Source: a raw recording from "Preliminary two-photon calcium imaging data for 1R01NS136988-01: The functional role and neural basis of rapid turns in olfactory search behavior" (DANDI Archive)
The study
GLNO neurons carry self-motion information through the paired noduli of the fly's central complex to EPG compass neurons, which track heading. The authors image left and right GLNO neurons in tethered flying Drosophila during mechanical or visual stimulation simulating rotation at different speeds, to ask how mechanosensation helps estimate self-rotation during rapid flight turns (saccades).

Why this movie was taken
It is one of many sessions, here with visual yaw motion in a 3-day-old female (sub-27; UAS-GCaMP7f;UAS-tdTomato x Gal4-R76E11). The two noduli lie one above the other; which is the fly's left is not stated. Left panel: GCaMP7f, brighter with calcium. Right panel: tdTomato, an activity-independent reference, same field. The file's channel labels appear swapped, so channels were assigned from their dynamics. Stimulus times and wing movements are not in the file. It is an excerpt (raw frames 651-1592 of 3109), 0 to 59.69 s, 157 frames about 0.38 s apart, each averaging 6 raw frames, which blurs faster changes. Background subtracted, 1.2 px smoothing, enlarged 4x, fixed contrast per panel; no motion or bleaching correction. Scale not recorded; the picture may be rotated or mirrored.

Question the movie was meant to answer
How, if at all, does GLNO calcium activity in each nodulus vary during a flight session with visual yaw motion?

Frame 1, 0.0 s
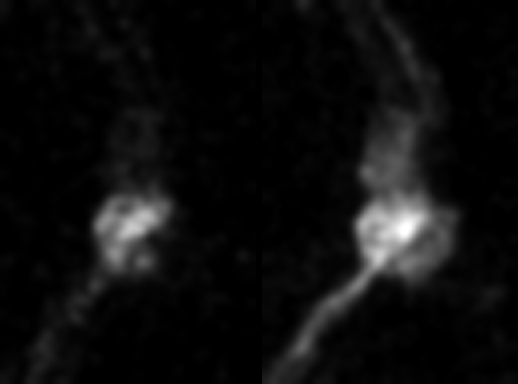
GLNO neurons link the gall and lateral accessory lobe to the noduli, a pair of small neuropils in the fly's central complex. Each nodulus here is a mass of fine GLNO arbors, which in other work are mostly presynaptic boutons supplied from the same side of the brain (PMC6283239), fed by a neurite bundle. The tdTomato reference shows a dense lower nodulus, a fainter one above it, and bundles leaving in opposite directions. In other work, stimulating GLNO neurons inhibits PEN cells (PMC6150698), whose turning signals shift the EPG heading bump (PMC5440168). A left-right difference in GLNO activity could therefore tell the compass which way, and perhaps how fast, the fly is rotating. The experiment asks how visual yaw motion changes calcium in each nodulus.

At this moment GCaMP7f is clearly bright in the lower nodulus, strongest along a central band, but barely visible in the upper one and in the neurites. The lower arbor also carries more tdTomato, so some of this contrast reflects more labelled membrane or better focus. Yet the upper nodulus seems dimmer in GCaMP7f than its tdTomato would predict, which suggests an existing calcium imbalance, probably tonic activity or a response already under way. The excerpt begins mid-recording without stimulus times, so one frame cannot separate these, and this is not a known resting baseline.

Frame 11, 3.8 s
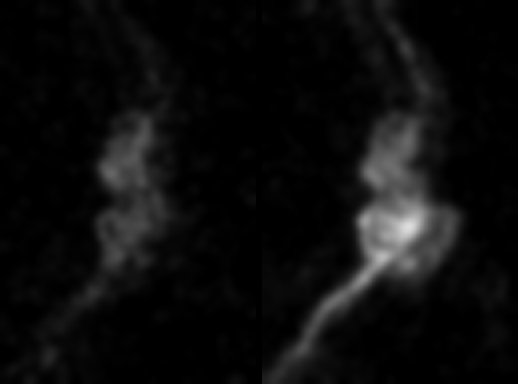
The two GLNO populations change in opposite directions, as a signed rotation signal would require. After a brief dip, calcium in the lower nodulus doubles between 0.8 and 1.1 s and stays high until about 2.7 s, while the upper nodulus remains nearly dark. The lower arbor then dims, and by 3.8 s its GCaMP7f signal has collapsed to less than a third of its peak while that of the upper arbor has risen more than fourfold and is the brighter of the two. tdTomato rises in one nodulus and falls in the other in step with GCaMP7f, as spill-over between channels would produce; the swings are far too small, and too opposed, for tissue movement to explain the calcium change.

The rapid drop suggests that excitatory drive to the lower side ended or inhibition arrived, with calcium then cleared within a few hundred milliseconds. A reversal or stop of visual yaw, or a turn attempted by the fly, could do this; stimulus times are missing. The initial imbalance therefore reflected changing activity rather than a fixed difference in labelling.

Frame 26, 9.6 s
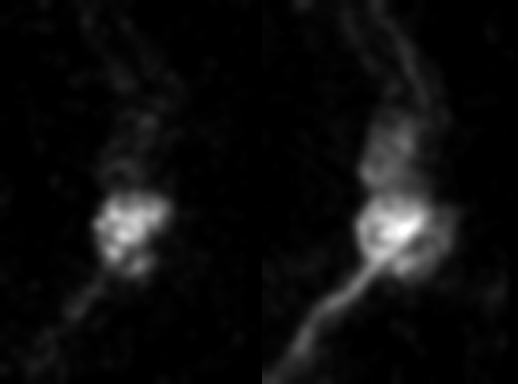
The lower GLNO population passes through a quiet spell of several seconds, then switches strongly back on, while the upper one moves the other way. Lower-nodulus calcium finishes its decay by about 5 s, roughly halving every 0.4 s as if entry had stopped, and then rests at a low level until 8 s. The upper nodulus stays brighter throughout, with fluctuating local spots, at four to six times its earlier dark level. Between 8.4 and 9.6 s the lower arbor ramps up throughout and the upper dims to a faint outline.

GCaMP7f in the lower neurite bundle fades and returns with its nodulus, suggesting that whole neurons are recruited, probably by spiking, rather than terminals alone.

The repeated opposition fits reciprocal, direction-dependent drive, perhaps with inhibition of the less active side. In proportion, the upper side's rise is about as large as the lower side's fall, so its smaller signal probably owes much to sparser labelling. It could still be release from suppression, with no rotation signalled. Whether yaw motion or the fly's own turning triggered the switch is unknown.

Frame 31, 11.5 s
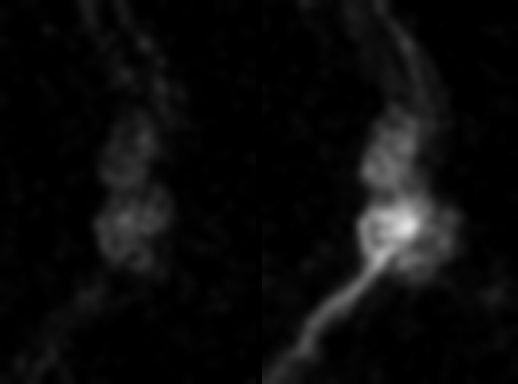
The GLNO pair leaves its one-sided state in two phases: a reciprocal swap, then a joint decline. Lower-nodulus calcium falls by almost half within about 0.8 s of 9.6 s, while the upper nodulus rises from a faint outline and peaks near 10.3 s, matching its partner. From 10.7 s both dim, ending weak and nearly balanced with the lower slightly brighter. Upper tdTomato moves with its GCaMP7f only by the small amount expected from spill-over, so movement is an unlikely cause.

The upper arbor ends dimmer than its peak but brighter than at 9.6 s. That fits suppression while the lower side was active, followed by a rebound or a brief drive for the opposite direction; simple release to a steady baseline explains the peak less well. The shared decline shows that the two sides are not strict mirror images. They may also receive a common input, perhaps linked to flight state, or both are relaxing as drive ends. Without stimulus times, the near-balance cannot be equated with no rotation.

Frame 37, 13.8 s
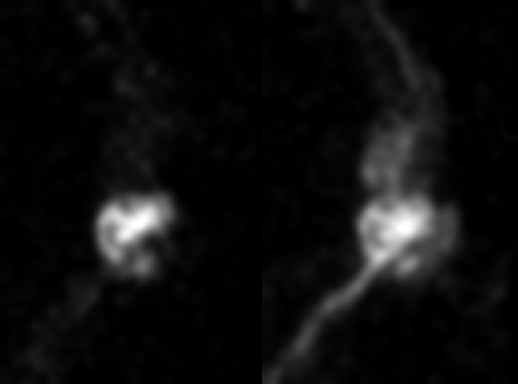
The lower GLNO population is abruptly driven again after a quiet spell, and its partner, already fading, falls silent. From 11.5 to 13.0 s the lower nodulus holds weak calcium, while the upper one brightens to a peak near 12.2 s and loses almost half of it by 13.0 s. Lower-nodulus GCaMP7f starts to rise only at 13.4 s and surges by 13.8 s, as the upper arbor drops almost to background.

The upper signal falls below its earlier weak level, which favours tonic activity that is actively suppressed. Its decline begins before the lower side rises, so oppositely tuned inputs explain the start better than crossed inhibition from the lower side, which could still complete the drop. The lower surge is uneven: the central band and one rim light up, while part of the tdTomato-labelled structure stays dim, perhaps belonging to less active neurons or branches. The lower neurite bundle brightens only modestly so far, so my earlier inference of whole-neuron recruitment gets little support here. A yaw stimulus or the fly's own turn could be the trigger.

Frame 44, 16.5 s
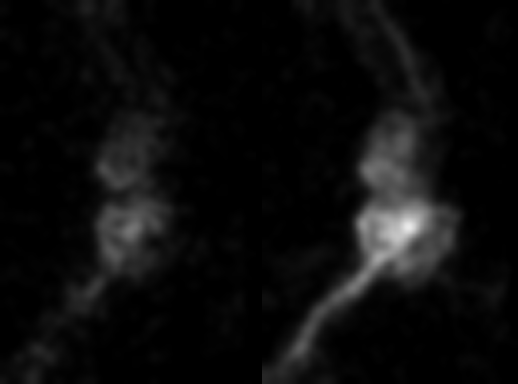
The lower GLNO population holds strong activity for about 2 s, then loses its drive as its partner recovers. Lower-nodulus calcium stays high through 15.3 s, begins to fall at 15.7 s and is weak by 16.5 s. The upper arbor remains nearly dark until a faint return at 16.1 s, becoming clear at 16.5 s.

Upper silence lasts as long as strong lower activity, and recovery follows the first decline. This supports sustained suppression of the upper side, whether by crossed inhibition or opposite tuning. The plateau suggests maintained input rather than one brief burst, perhaps prolonged yaw motion.

GCaMP7f in the lower neurite bundle brightens gradually, by more than half, and persists while the arbor dims. My doubt about whole-neuron recruitment was therefore premature: the neurites probably gain and clear calcium more slowly. Bundle tdTomato changes much less, so focus plays at most a small part.

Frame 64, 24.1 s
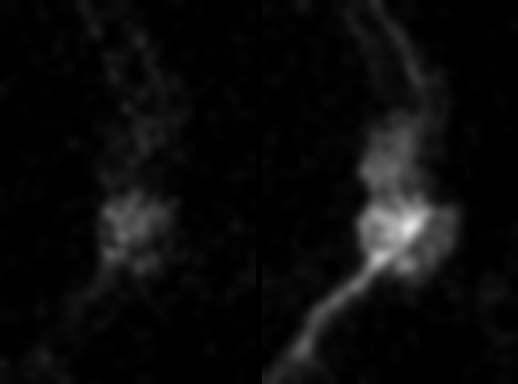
The balance tips toward the upper GLNO population for several seconds, with one lapse, then swings back. The upper arbor leads from 16.8 s as lower-nodulus calcium finishes falling. Between 18.7 and 19.5 s the upper arbor loses about half its calcium, although the lower barely brightens, then it recovers and leads again from 19.9 to 23.0 s. Neither the lapse nor this second rise goes with a visible lower surge, so suppression by a strongly active partner and rebound from it both explain them poorly. The upper side probably has its own input, for the opposite direction of rotation or tonic, that waxes and wanes.

From 23.3 s the lower arbor brightens moderately, and by 24.1 s the upper has almost gone dark. Lower calcium is well below its earlier plateaus, yet most of the upper signal is gone, so upper suppression does not simply scale with lower activity. The lower arbor's faint signal while the upper leads is close to its own lowest level, about a fifth of its plateau, so it too is nearly silent then.

GCaMP7f in the upper neurites outlasts the arbor's drop, consistent with the slower neurite clearance suggested for the lower bundle, though this signal is near noise.

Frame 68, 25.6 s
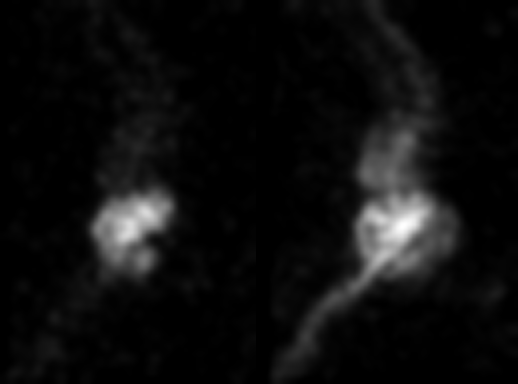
The GLNO pair reverses balance twice in about 1.5 s, ending in a strong drive to the lower side. The lower arbor's moderate activity lasts through 24.5 s, then weakens by 24.9 s as the upper arbor recovers and overtakes it. Both are weakly active and balanced at 25.3 s. By 25.6 s lower calcium has surged within one frame interval and the upper arbor is again a faint outline. So brief switches occur alongside the earlier multi-second states; a short turn attempt or a change in yaw motion could cause either.

The upper arbor is about as faint now as at 24.1 s, when lower activity was far weaker, so upper calcium does not simply track its partner. It is still above the near-darkness of the plateau around 15 s, probably because calcium is still clearing. The surge again spares part of the tdTomato-labelled lower structure, as at 13.8 s, so the difference is consistent from one episode to the next. The lower neurites have not brightened yet, again trailing their arbor.

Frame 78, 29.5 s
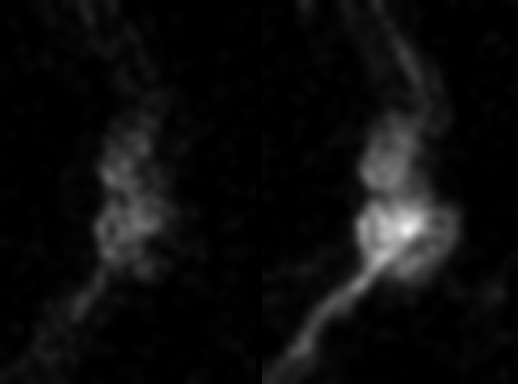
The lower GLNO population holds its strong drive for about 3 s, then loses it within 0.8 s as its partner is released. Lower-nodulus calcium climbs further by 26.4 s, stays high with a partial dip near 28.3 s, and is still strong at 28.7 s. By 29.5 s it has collapsed and the upper arbor has returned to a similar weak level. This episode outlasts the earlier 2 s plateau, so duration varies, probably with how long a yaw stimulus or the fly's own turning persists.

GCaMP7f in the lower neurites is visible by 26.4 s and remains at 29.5 s after the arbor has dimmed. Their absence at 25.6 s was therefore probably a recruitment delay, which supports slower calcium gain and clearance in the neurites. The weakly active part of the lower arbor stays dim throughout, so late recruitment does not explain it.

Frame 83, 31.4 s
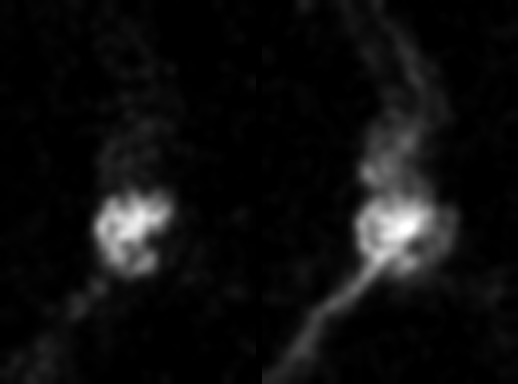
The lower GLNO population is driven hard again after only about 1.5 s of weak, near-balanced activity. From 29.5 to 30.6 s both noduli lose calcium, the lower more steeply, with the upper leading slightly near 30.2 s. By 31.0 s the lower arbor has surged within one frame interval, and it brightens a little more by 31.4 s.

Here the upper arbor shows no rebound peak like the one at 10.3 s, so rebound is not an obligatory result of ending lower activity; the earlier peak more likely needed its own drive. Upper GCaMP7f drops by 31.0 s and fades further by 31.4 s, probably as residual calcium clears after its drive is withdrawn or suppressed.

The lower neurites fade during the lull, have not brightened at 31.0 s and only partly recover by 31.4 s, again lagging their arbor. The same part of the tdTomato-labelled structure stays dim, so the active subset recurs.

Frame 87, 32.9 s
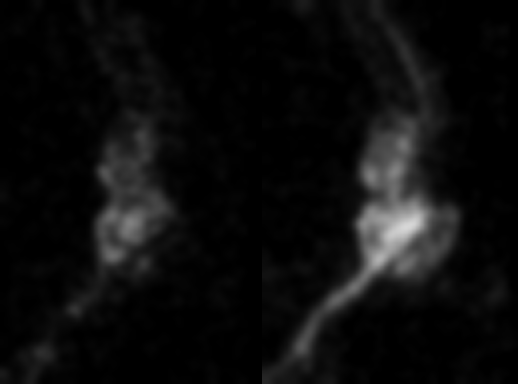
The lower GLNO population's drive ends after little more than a second, and its partner is released as it fades. Lower-nodulus calcium is strong at 31.4 and 32.1 s with a partial dip between, falls to a moderate level at 32.5 s and is weak by 32.9 s, though still above the upper arbor. The upper nodulus reappears at 32.5 s and becomes clear by 32.9 s.

The lower arbor is about equally bright during the dip and at 32.5 s, yet the upper arbor stays nearly dark in the first case and recovers in the second. Suppression therefore probably outlasts a brief weakening of the lower side, or comes from a separate opposite-tuned input. The dip spans only one frame, so this is tentative.

The lower neurites stay visible as their arbor dims, again consistent with slower clearance.

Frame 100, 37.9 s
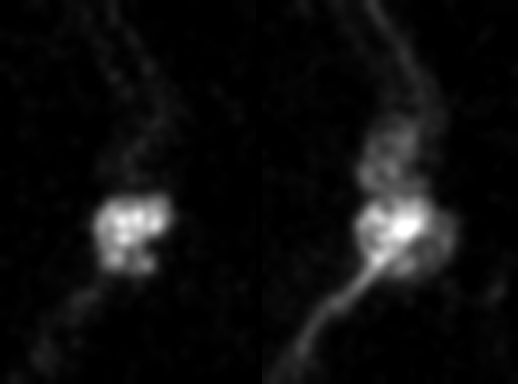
The upper GLNO population mostly leads for about 4 s, interrupted by a short burst on the lower side, which is then strongly driven again. Lower-nodulus calcium falls to its resting level by 33.7 s as the upper arbor brightens. By 35.2 s the upper has dimmed until the two balance, and at 35.6 s the lower arbor jumps to about half its plateau while the upper fades to an outline. Within 0.8 s this is reversed, and the upper leads again at 36.3 and 37.1 s. So short pulse, such as a brief turn attempt, still produces opposite changes on the two sides.

The upper dims somewhat at 36.7 s, and at 37.5 s the lower arbor surges within one frame interval and stays high at 37.9 s, when the upper is almost at background. Relative to its tdTomato, the upper side's lead comes close to the lower's surges, and each side swings about fivefold, so its dimmer signal mostly reflects sparser labelling rather than weaker drive for that direction.

The lower neurites fade during the lull, are still dark at 37.5 s and brighten a little by 37.9 s, consistent with slower calcium changes there. The same side of the lower structure stays dim.

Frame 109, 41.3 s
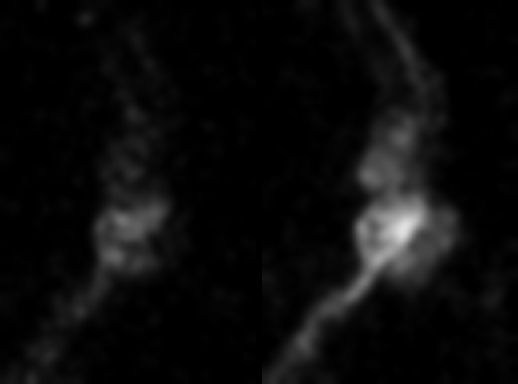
The lower GLNO population holds its strong drive for about 3 s, then loses it while its partner stays suppressed. Lower-nodulus calcium dips partially at 38.3 s, peaks around 39.0 to 40.2 s, starts to fall at 40.6 s and is weak by 41.3 s, though still above the upper arbor. The upper nodulus stays almost dark throughout and has barely begun to return at 41.3 s.

That is a late release: when the lower side fell to this level near 16.5, 29.5 and 32.9 s, the upper had already recovered about twice as much. The upper arbor also stays silent through the early dip, as it did in the dip between 31.4 and 32.1 s. Together these strengthen the idea that upper activity depends on a separate, opposite-tuned input, or that suppression can outlast the lower side's activity. Such dips recur within these episodes, so the drive is probably uneven, perhaps varying with yaw motion or turning effort. The lower side also decays more gradually than before, as if its drive were withdrawn in steps.

GCaMP7f in the lower neurites is clearer by 40.6 s and persists as the arbor dims, again fitting slower gain and clearance.

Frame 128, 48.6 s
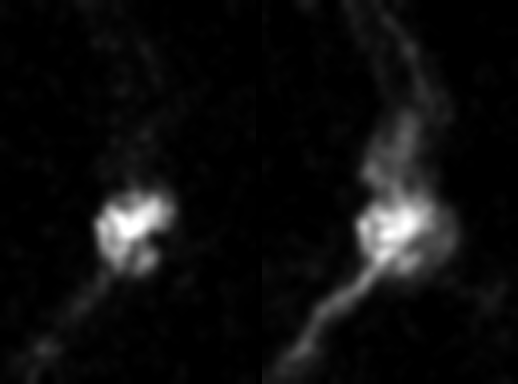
The GLNO pair keeps trading dominance for about 6 s, including a second lower episode, before the lower population is driven hard again. By 42.5 s lower-nodulus calcium has fallen and the upper arbor has overtaken it, leading until it dims at 43.6 s. At 44.0 s the lower arbor surges within one frame interval and stays strong for about a second, while the upper drops to a faint haze. At 45.2 s the lower has fallen by half and the upper has more than doubled, so the moment when both look bright is a crossing of opposite changes rather than a shared rise.

The upper arbor then holds its lead until 46.7 s and fades to weak by 47.4 s, while the lower brightens only slightly. The lower climbs at 47.8 and 48.2 s and reaches a bright state at 48.6 s, with the upper almost silent. Here the upper loses most of its calcium about a second before the lower surges, as also hinted at 13.0 s. An oppositely tuned input that is withdrawn from one side before it drives the other explains this better than inhibition from a lower side that is not yet active.

The same side of the lower structure stays dim. Its neurites brighten a little during the one-second episode and again at 48.6 s, trailing the arbor.

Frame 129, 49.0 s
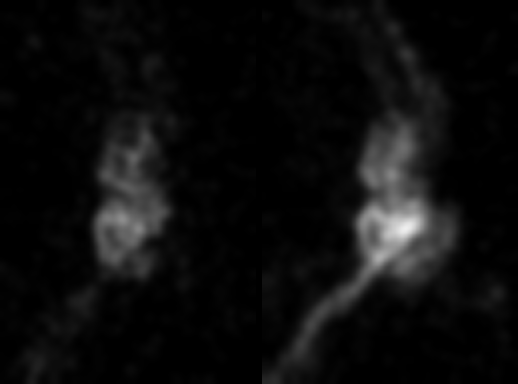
The strong drive to the lower GLNO population ends abruptly, and its partner is released almost at once. Within one frame interval, lower-nodulus calcium falls to about half of its level, while the upper arbor goes from near silence to a clear outline. tdTomato changes far less on both sides and cannot explain either. So fast a fall, about as quick as in earlier endings, suggests that calcium entry nearly stopped, as it would after a short turn attempt or a brief yaw input.

The upper side recovers while the lower is still moderately active, as it did at 32.5 s. In the partial dips near 31.8 and 38.3 s, when the lower stayed brighter than now, it did not, and at 41.3 s it was still dark with the lower even weaker. Suppression therefore does not follow lower calcium in a fixed way, which favours a separate, opposite-tuned input, though crossed inhibition with a threshold and delay remains possible.

The central band loses most, leaving a more even signal across the lower arbor. The lower neurites stay faint, as expected if they gain calcium too slowly to follow a brief episode.

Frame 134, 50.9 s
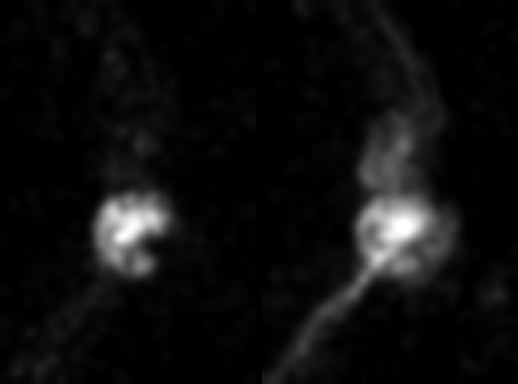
The lower GLNO population finishes losing its drive, passes through a weak state of about 1.5 s, and is then driven hard again. Lower-nodulus calcium falls further by 49.4 s while the upper arbor brightens and takes the lead, reaching its highest level so far. The upper then fades, leaving the two near balance at 50.1 s and the lower slightly ahead at 50.5 s. By 50.9 s the lower arbor has surged within one frame interval and the upper is almost silent.

The upper side has lost more than half its peak calcium by 50.5 s, while the lower is still weak. Crossed inhibition from a strongly active lower side cannot easily explain that early loss, which adds to the case for separate, opposite-tuned inputs. Direct suppression may still deepen the final drop.

The same side of the lower structure stays dim, and its neurites remain faint, as in earlier abrupt onsets. Resumed yaw motion or another turn attempt could be the trigger.

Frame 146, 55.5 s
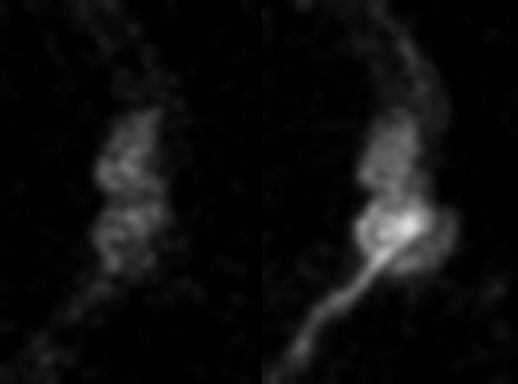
The lower GLNO population sustains a strong episode for almost 3 s, loses most of its drive, fires one short second burst, and then lets its partner recover. Lower-nodulus calcium climbs to a plateau around 51.3 to 52.8 s and weakens steadily to a trough at 54.3 s, less than half the plateau. It doubles within one frame interval at 54.7 s and falls away at once. By 55.5 s it is weak, and the upper arbor has returned and leads.

During the 54.3 s trough the upper arbor regains only a faint signal, although at 49.0 s it recovered with the lower side somewhat brighter than this. Upper calcium therefore does not depend simply on lower calcium, which again fits separate, opposite-tuned inputs. The slow decline and brief burst probably reflect uneven yaw motion or turning effort.

The lower neurites brighten by 51.7 s, fade from 52.8 s and barely respond to the burst, as expected if they follow sustained drive better than brief drive.

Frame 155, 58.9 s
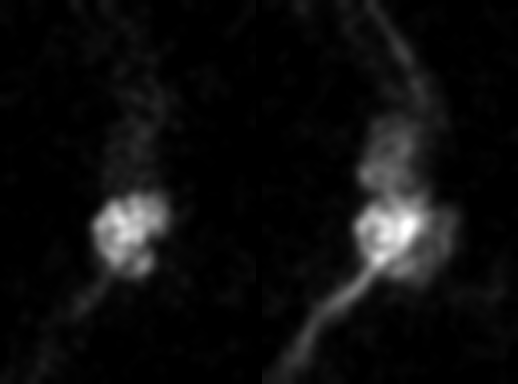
The upper GLNO population keeps its lead for about 2.5 s, then the lower one is driven hard again. Lower-nodulus calcium keeps falling after 55.5 s to its resting level while the upper arbor stays brighter, with a dip near 57.0 s. The lower regains a little at 58.2 s, climbs at 58.5 s as the upper begins to fall, and by 58.9 s is strongly active though still below its plateaus, with the upper reduced to a faint haze. Here the two sides change together in opposite directions, without the early upper loss seen before 48.6 and 50.9 s, so the order of the swap varies.

GCaMP7f in the upper neurites is visible from 56.6 to 58.2 s and fades as their arbor is silenced. This suggests that the upper signal reflects activity of whole neurons. The lower neurites are only faintly visible beside their newly active arbor.

The same side of the lower structure stays dim during the surge, as it does while the upper side leads. Renewed yaw motion or a turn attempt could be the trigger.

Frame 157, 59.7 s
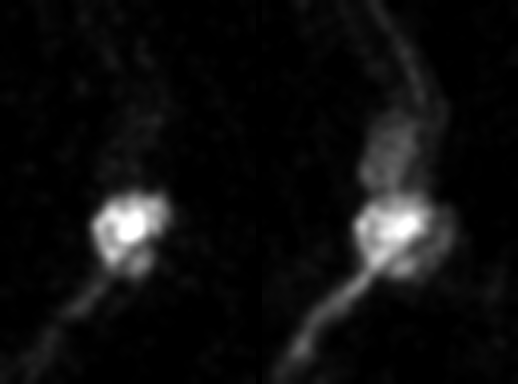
The lower GLNO population is driven harder still, and its partner is suppressed close to background. Calcium in the lower nodulus climbs most along the central band, which reaches the display limit by 59.3 s and stays there at 59.7 s, so the true peak there may be higher. The upper haze fades further while its tdTomato remains plainly visible; residual calcium is probably clearing under continued suppression.

GCaMP7f in the lower neurites is faint at 59.3 s and clearer by 59.7 s, again trailing the arbor. The same side of the lower structure stays dim.

The excerpt ends mid-episode. Across it, strong, variable-length lower episodes repeatedly coincide with upper silence, separated by states in which the upper usually leads. Each side swings about fivefold, so the upper's dimmer signal probably owes most to sparser labelling, and the two behave as near-reciprocal partners. This fits a signed rotation signal, but without stimulus or wing records, visual yaw and the fly's own turning remain inseparable.

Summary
GLNO neurons carry self-motion signals into the paired noduli. In other work they inhibit PEN cells (PMC6150698), whose turning signals shift the EPG heading bump (PMC5440168), so a left-right difference in GLNO activity could report rotation direction. In this movie the lower GLNO population alternated between strong, variable-length episodes (about 1.1-3.1, 9.6, 13.8-15.7, 25.6-28.7, 31.0-32.1, 37.5-40.6, 44.0-44.8, 48.2-48.6, 50.9-53.6, briefly at 54.7 and from 58.9 s, with a half-sized burst at 35.6 s) and quiet states. Several onsets took one frame interval. The upper arbor was nearly silent during these episodes and returned as they ended, usually leading (for example 16.8-18.4, 20.3-23.0 and 55.5-58.2 s). The two signals were strongly opposed across the excerpt (correlation about -0.84). Opposite-tuned inputs, perhaps with crossed inhibition, probably produce this. Brief joint declines after 10.3 and 29.5 s hint at a weak shared influence or simple relaxation. tdTomato followed GCaMP7f slightly, by the same proportion in both noduli, as channel spill-over would; with that removed it was nearly constant, so movement and focus explain little of the swings.

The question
The movie answers this partly. GLNO calcium clearly varies in both noduli, largely in opposition: the lower is strong and the upper nearly silent at 31.4 and 59.7 s, the reverse holds at 21 and 46 s, and both are active during crossings such as 16.5 and 49.0 s. Each side swings about fivefold, and relative to tdTomato their peaks are similar, so the upper's dimmer signal mostly reflects less labelled membrane. This fits a signed rotation signal, but the movie cannot show that visual yaw drives it, because stimulus times and wing movements are missing. Spontaneous turning or flight state could contribute. Without knowing which nodulus is left, direction preference cannot be assigned, and speed tuning cannot be tested. Averaging also hides changes faster than about 0.4 s.

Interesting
First, the upper arbor's loss is not set by lower activity. It was largely gone at 19.5 s with the lower quiet and at 41.3 s with the lower weak, yet it had recovered at 49.0 s with the lower still moderately active. Before several lower surges (13.8, 48.6 and 50.9 s) it faded up to about a second earlier, though not before all. This suggests partly independent, opposite-tuned input. I am moderately sure. Silencing one GLNO side while imaging the other during yaw would test crossed inhibition.

Second, one side of the tdTomato-labelled lower structure stayed dim in every surge (31.4, 59.7 s) and in the quiet states. It may contain less active branches, have weak GCaMP7f expression, or be another labelled cell type, since GLNO boutons are largely confined to the dorsal nodulus compartment (PMC6283239). The pattern is clear, its cause uncertain. Single-cell labelling, volumetric imaging and yaw in both directions could separate these.

Third, neurite calcium rose and fell later than its arbor, by about 0.4-0.8 s in the lower bundle (as at 16.5 s) and about 0.4 s in the upper, perhaps reflecting slower gain and clearance. Confidence is moderate: the lag recurs throughout, but the signal is faint and close to the frame interval. Faster, motion-corrected imaging with voltage recording would test this.

